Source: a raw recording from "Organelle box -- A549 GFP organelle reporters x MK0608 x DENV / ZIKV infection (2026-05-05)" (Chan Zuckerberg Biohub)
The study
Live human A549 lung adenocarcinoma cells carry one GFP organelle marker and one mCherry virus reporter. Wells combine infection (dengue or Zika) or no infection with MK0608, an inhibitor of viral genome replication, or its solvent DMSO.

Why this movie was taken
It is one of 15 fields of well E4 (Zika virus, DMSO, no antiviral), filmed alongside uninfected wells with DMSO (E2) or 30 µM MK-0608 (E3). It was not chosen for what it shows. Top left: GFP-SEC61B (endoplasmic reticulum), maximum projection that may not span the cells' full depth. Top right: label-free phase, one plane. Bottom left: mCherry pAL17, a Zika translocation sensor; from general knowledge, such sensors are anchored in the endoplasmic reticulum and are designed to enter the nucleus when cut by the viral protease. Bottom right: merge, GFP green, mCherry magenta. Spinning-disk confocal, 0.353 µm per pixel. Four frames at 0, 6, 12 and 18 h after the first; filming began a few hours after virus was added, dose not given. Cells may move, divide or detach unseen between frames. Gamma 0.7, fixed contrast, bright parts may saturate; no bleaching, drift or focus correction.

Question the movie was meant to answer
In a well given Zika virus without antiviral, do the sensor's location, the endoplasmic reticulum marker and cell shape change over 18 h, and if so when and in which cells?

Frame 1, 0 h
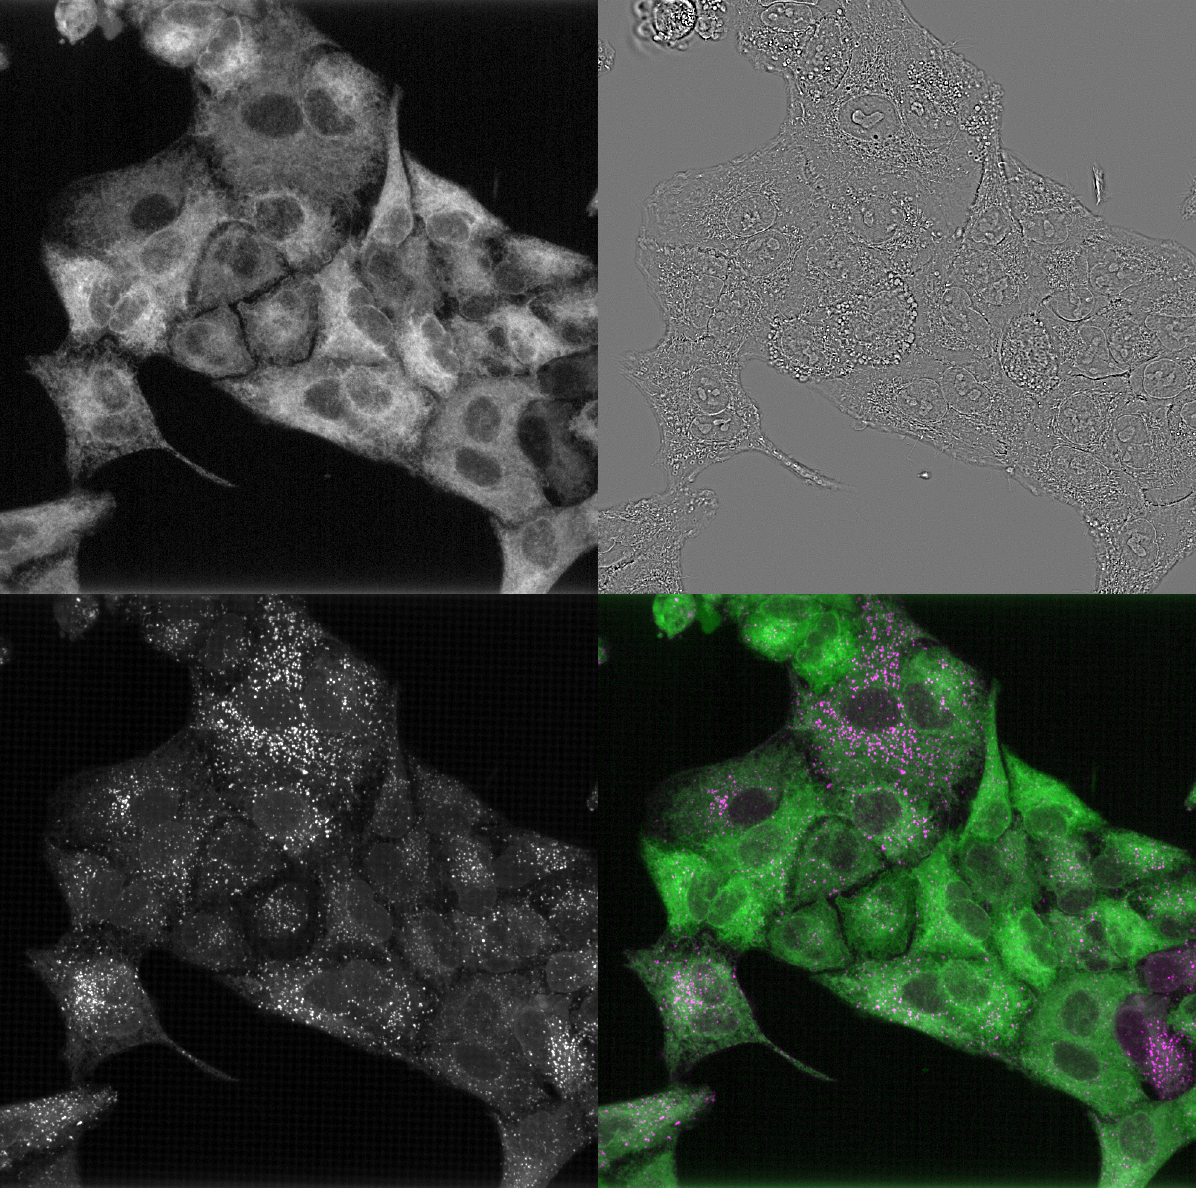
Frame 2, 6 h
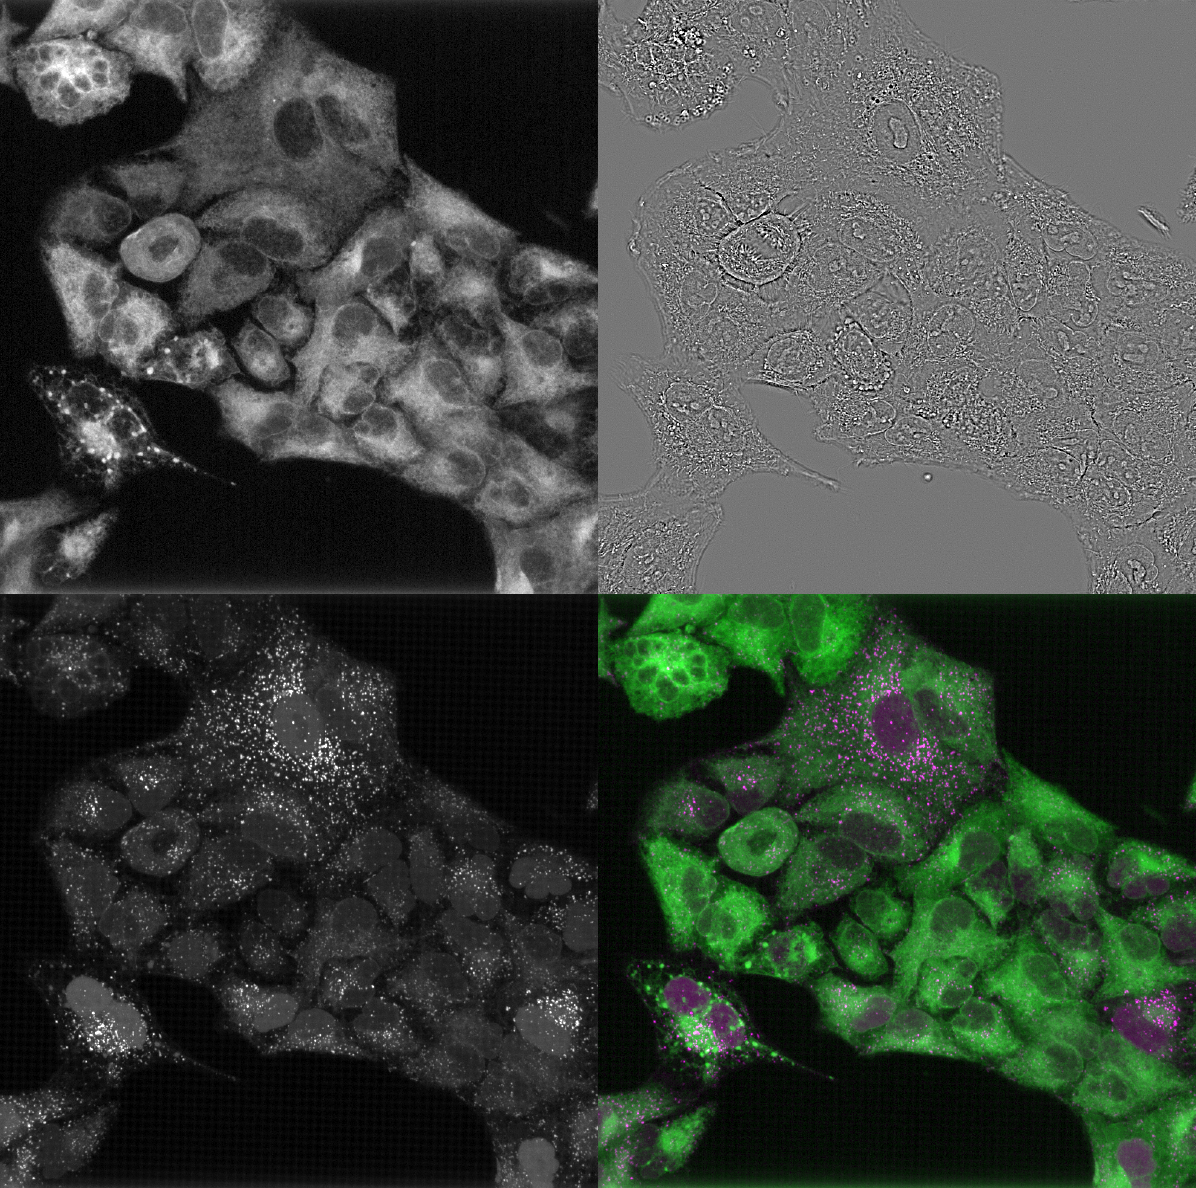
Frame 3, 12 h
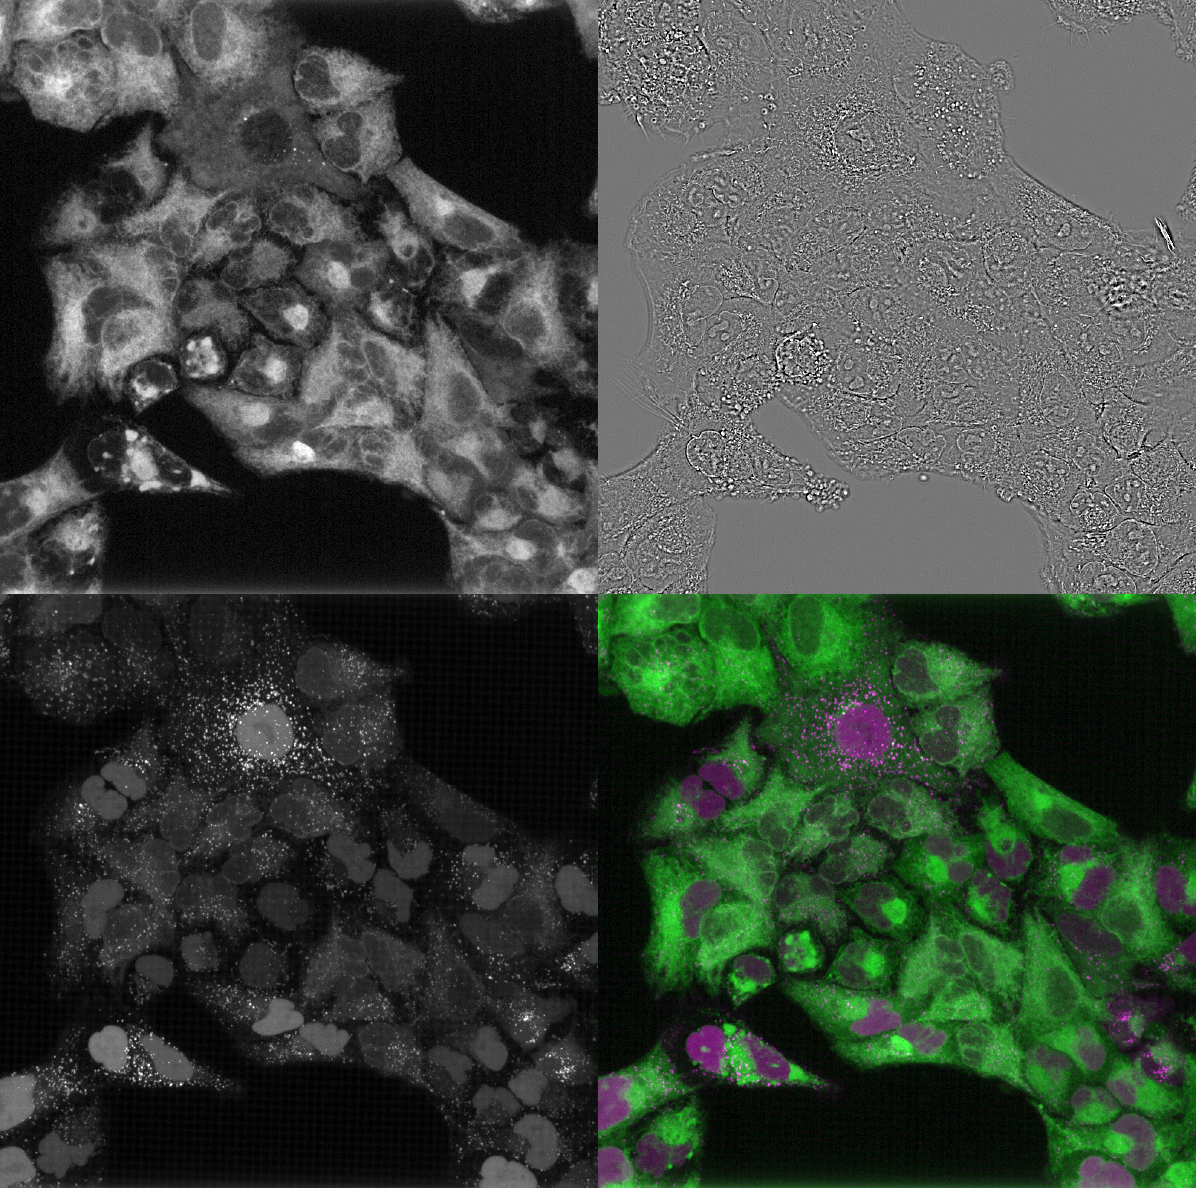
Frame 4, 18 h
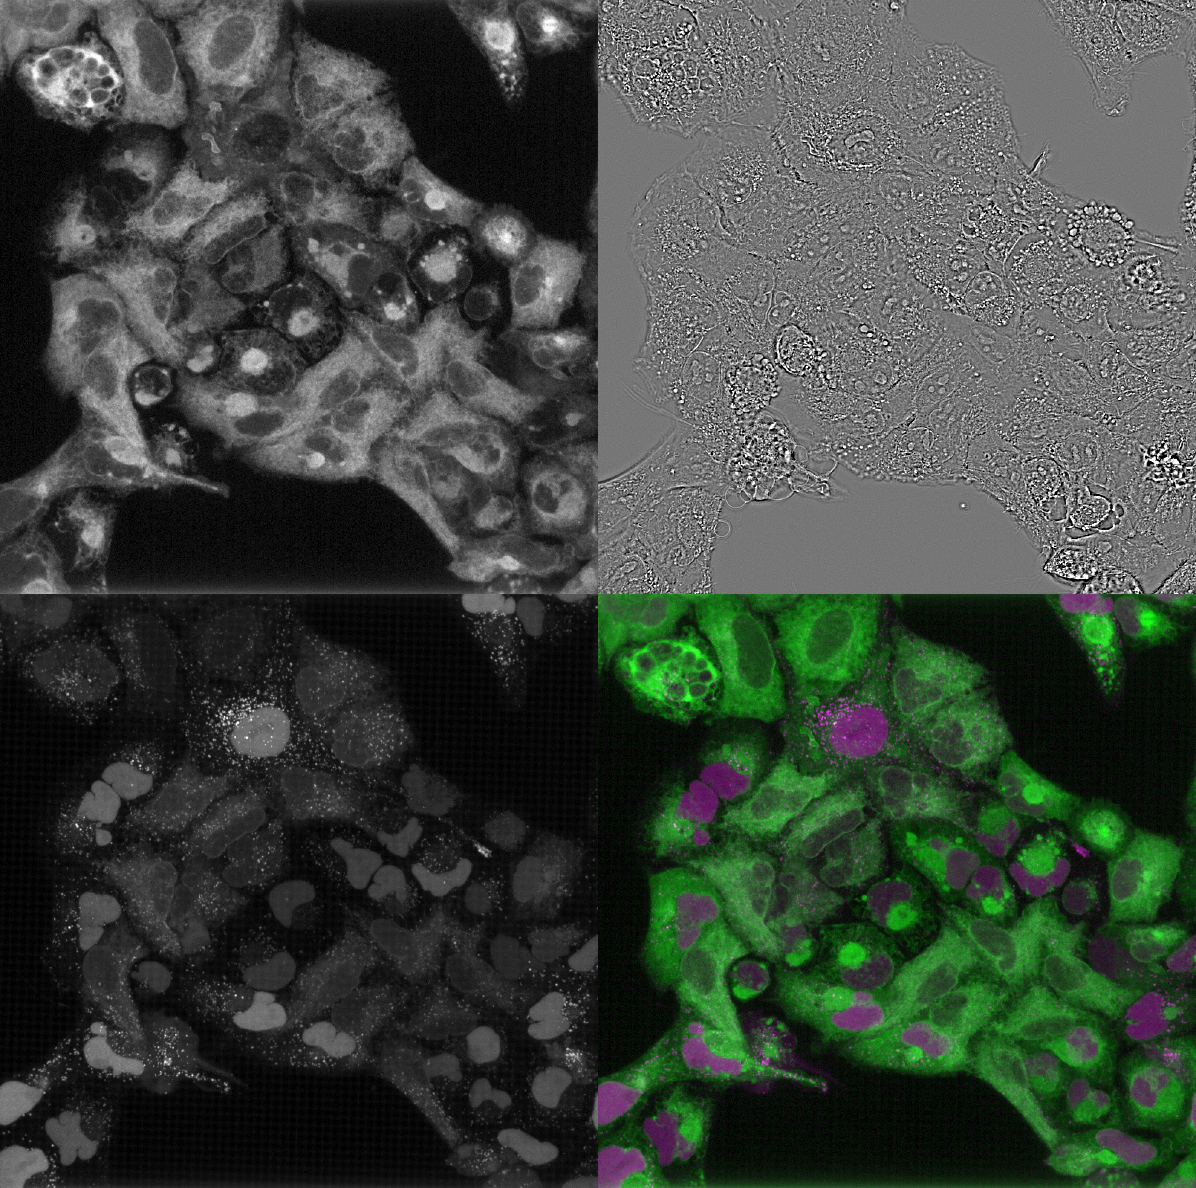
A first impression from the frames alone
One cell keeps a strongly mCherry-filled nucleus for about 12 h with almost no ER collapse. Seen: nuclear mCherry is raised at 6 h, much brighter at 12 h and held at 18 h. SEC61B stays a fine diffuse network until a few curled SEC61B-rich ribbons appear beside the nucleus at 18 h. Smaller cells reach compact masses within one or two frames. Known: the sensor is designed to report viral protease, while membrane gathering needs other viral and host functions. Inference: protease activity and ER gathering may have separate thresholds. A large cytoplasm may dilute the membrane-remodelling factors, or high sensor expression may make release visible early. The ribbons may be an early state of the mass.

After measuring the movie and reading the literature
Giant cell: virus sensor fires, ER stays spread
In a well given Zika virus, one unusually large cell kept a raised infection-sensor signal in its nucleus from 6 to 18 hours without its endoplasmic reticulum gathering into the bright lump seen in many other sensor-positive cells; why is untested.

Untested first: there is no stain for viral protein or RNA, no frame after 18 h, no normalisation to total sensor and no z-stack. Cause and mechanism are therefore open, and the claim covers one clear cell.

What is seen: a giant cell, recognisable in four of four frames, shows nuclear mCherry rising 0.077, 0.141, 0.264, 0.279, with nucleus/cytoplasm ratio from 0.62 to 3.78. The signal is raised from 6 h but strong only at 12 and 18 h. Its SEC61B does not form a compact mass. At 12 h its contrast, 1.40, is the lowest of 67 bright nucleus-frames (median 2.89); at 18 h, 1.89, it is one of 6 of 67 at or below 1.9. Its ER is not untouched: it dims, shows dots at 12 h, and two bright-rimmed bodies at 18 h, at least one matched in phase.

Controls: one large punctate cell in an uninfected well stays at 0.59-0.74, and a strict detector finds 0 nuclei in 8 uninfected frames against 171 in infected fields. A looser threshold found 42 objects in those uninfected frames, probably puncta clusters but not individually checked. The uninfected giant also dims, so dimming is not a viral sign.

Repeats: no clear repeat in three other fields of the well; one partial repeat, an ordinary-sized cell with a dimmer nucleus and a ring-like ER.

Measurements against a simple story: at 6 h most of 18 detected nuclei already had raised ER contrast, so I cannot say that nuclear signal usually comes first. The population link between nuclear signal and contrast is weak (rho 0.13-0.18). The size idea has the expected sign but is weak (rho -0.14, p 0.08), and the E4_7 counterexample is spread but not a matched giant.

Could the display have produced it? The GFP maximum projection may not span the cell, so a mass out of range could be missed, and a fragment from another cell could look like a ribbon. Even dimmer cells in E4_15 show masses, which makes a miss less likely. The projection cannot easily explain the progressive nuclear mCherry, though overlying puncta add noise. Six-hour sampling hides onset order and any short-lived mass.

Commitment: an infected cell (about 85%) with a slow or early ER response (about 55%), both inferred. High sensor level may contribute.

Nearest opened paper: PMC10754076 already lists Zika-infected cells with normal ER and no cluster; PMC9640912 followed both readouts for dengue and found strong correlation. What remains new is a single cell in which both readouts were followed and separate. That is a lead, not a finding.

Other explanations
Not mutually exclusive; all causes are untested.
1. High sensor expression makes release visible early (about 40% as a main contributor). For: very bright puncta at 0 h, by eye and sum 673. Against: a similarly punctate uninfected cell (750) does not show nuclear filling. Puncta were not ranked across cells, and total sensor was not normalised.
2. Large cytoplasm dilutes remodelling factors (about 15%). For: the only clear case is a giant cell; in nucleus-frames, area-contrast rho is -0.14 (p 0.08), the expected sign but weak and not independent. Against: a spread cell in E4_7 has nuclear mCherry 0.35-0.43 and a mass, but its nucleus is not giant and is cut by the edge at 12 h, so it is not a full match; a large cell in E4_14 has a mass by eye; of 8 other detections of >=1700 px only 1 has contrast <=1.9, though some are joined nuclei. The partial repeat is ordinary in size.
3. Protease activity and ER gathering have separate thresholds (about 12%). Compatible, untested. The whole-population link is weak: nuclear mCherry versus contrast rho 0.13, p 0.08; ratio versus contrast rho 0.18, p 0.017.
4. Leakage or overexpression without infection (about 10%). Against: uninfected controls above. The sole matched large control is one cell.
5. Mass missed by the projection or by low SEC61B (about 10%). Against: even dimmer cells in E4_15 show masses.
6. Ribbons: early mass, alternative end state, or a fragment lying over the cell. Similar bright-rimmed bodies occur in E4_7 and E4_14. Cannot tell.

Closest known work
Nearest opened: PMC10754076 (opened in part). Live imaging of Zika-driven ER clustering that converges beside the nucleus in HeLa cells. Same: infected cells are sorted into those with a main mass, with several clusters, and with 'normal ER networks without ER cluster'; >80% have the mass at 32 hpi. Differs: no protease sensor in the passages read.
PMC9640912 (opened in part): dengue, U2OS, NLS protease reporter with ER marker in live single cells; nuclear signal from about 8 hpi; strong positive correlation with perinuclear ER intensity. Differs: virus, cell line; no separated cell described in the passages read.
PMC5850402 (keyword passages only): A549 cells with a Zika NLS-GFP reporter, nuclear entry and death; no ER marker in those passages.
PMC7708840 and PMC11915877: abstracts only; central ER reorganisation by Zika, and ER concentration by JEV NS1.
Left as new: one cell followed with both readouts in which they separate for 6-12 h. Infected cells lacking ER clusters are already a described class.

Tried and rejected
Fixed threshold of 0.20 on median-filtered mCherry: gave 3-7 objects per uninfected frame (42 in 8 frames), so rejected. I take these for puncta clusters, but did not view them one by one. The stricter detector gave 0 there and at 0 h, and 171 in infected fields; it misses dim nuclei.
Cell size as predictor: weak, not established.
Texture index: not used, see observation details.
SEC61B-low giant cell in E4_7: sensor-negative, SEC61B near background, uninformative.
E4_14 case at about (405-411, 65): nuclear 0.081, 0.148, 0.158 at 6, 12, 18 h; contrast 1.34 and 1.65; its ER forms a contracted ring, so only a partial repeat.
Withdrawn from my first draft: that nuclear signal before the mass is the usual order, that the E4_7 cell is a matched giant, and that the ER becomes coarser.

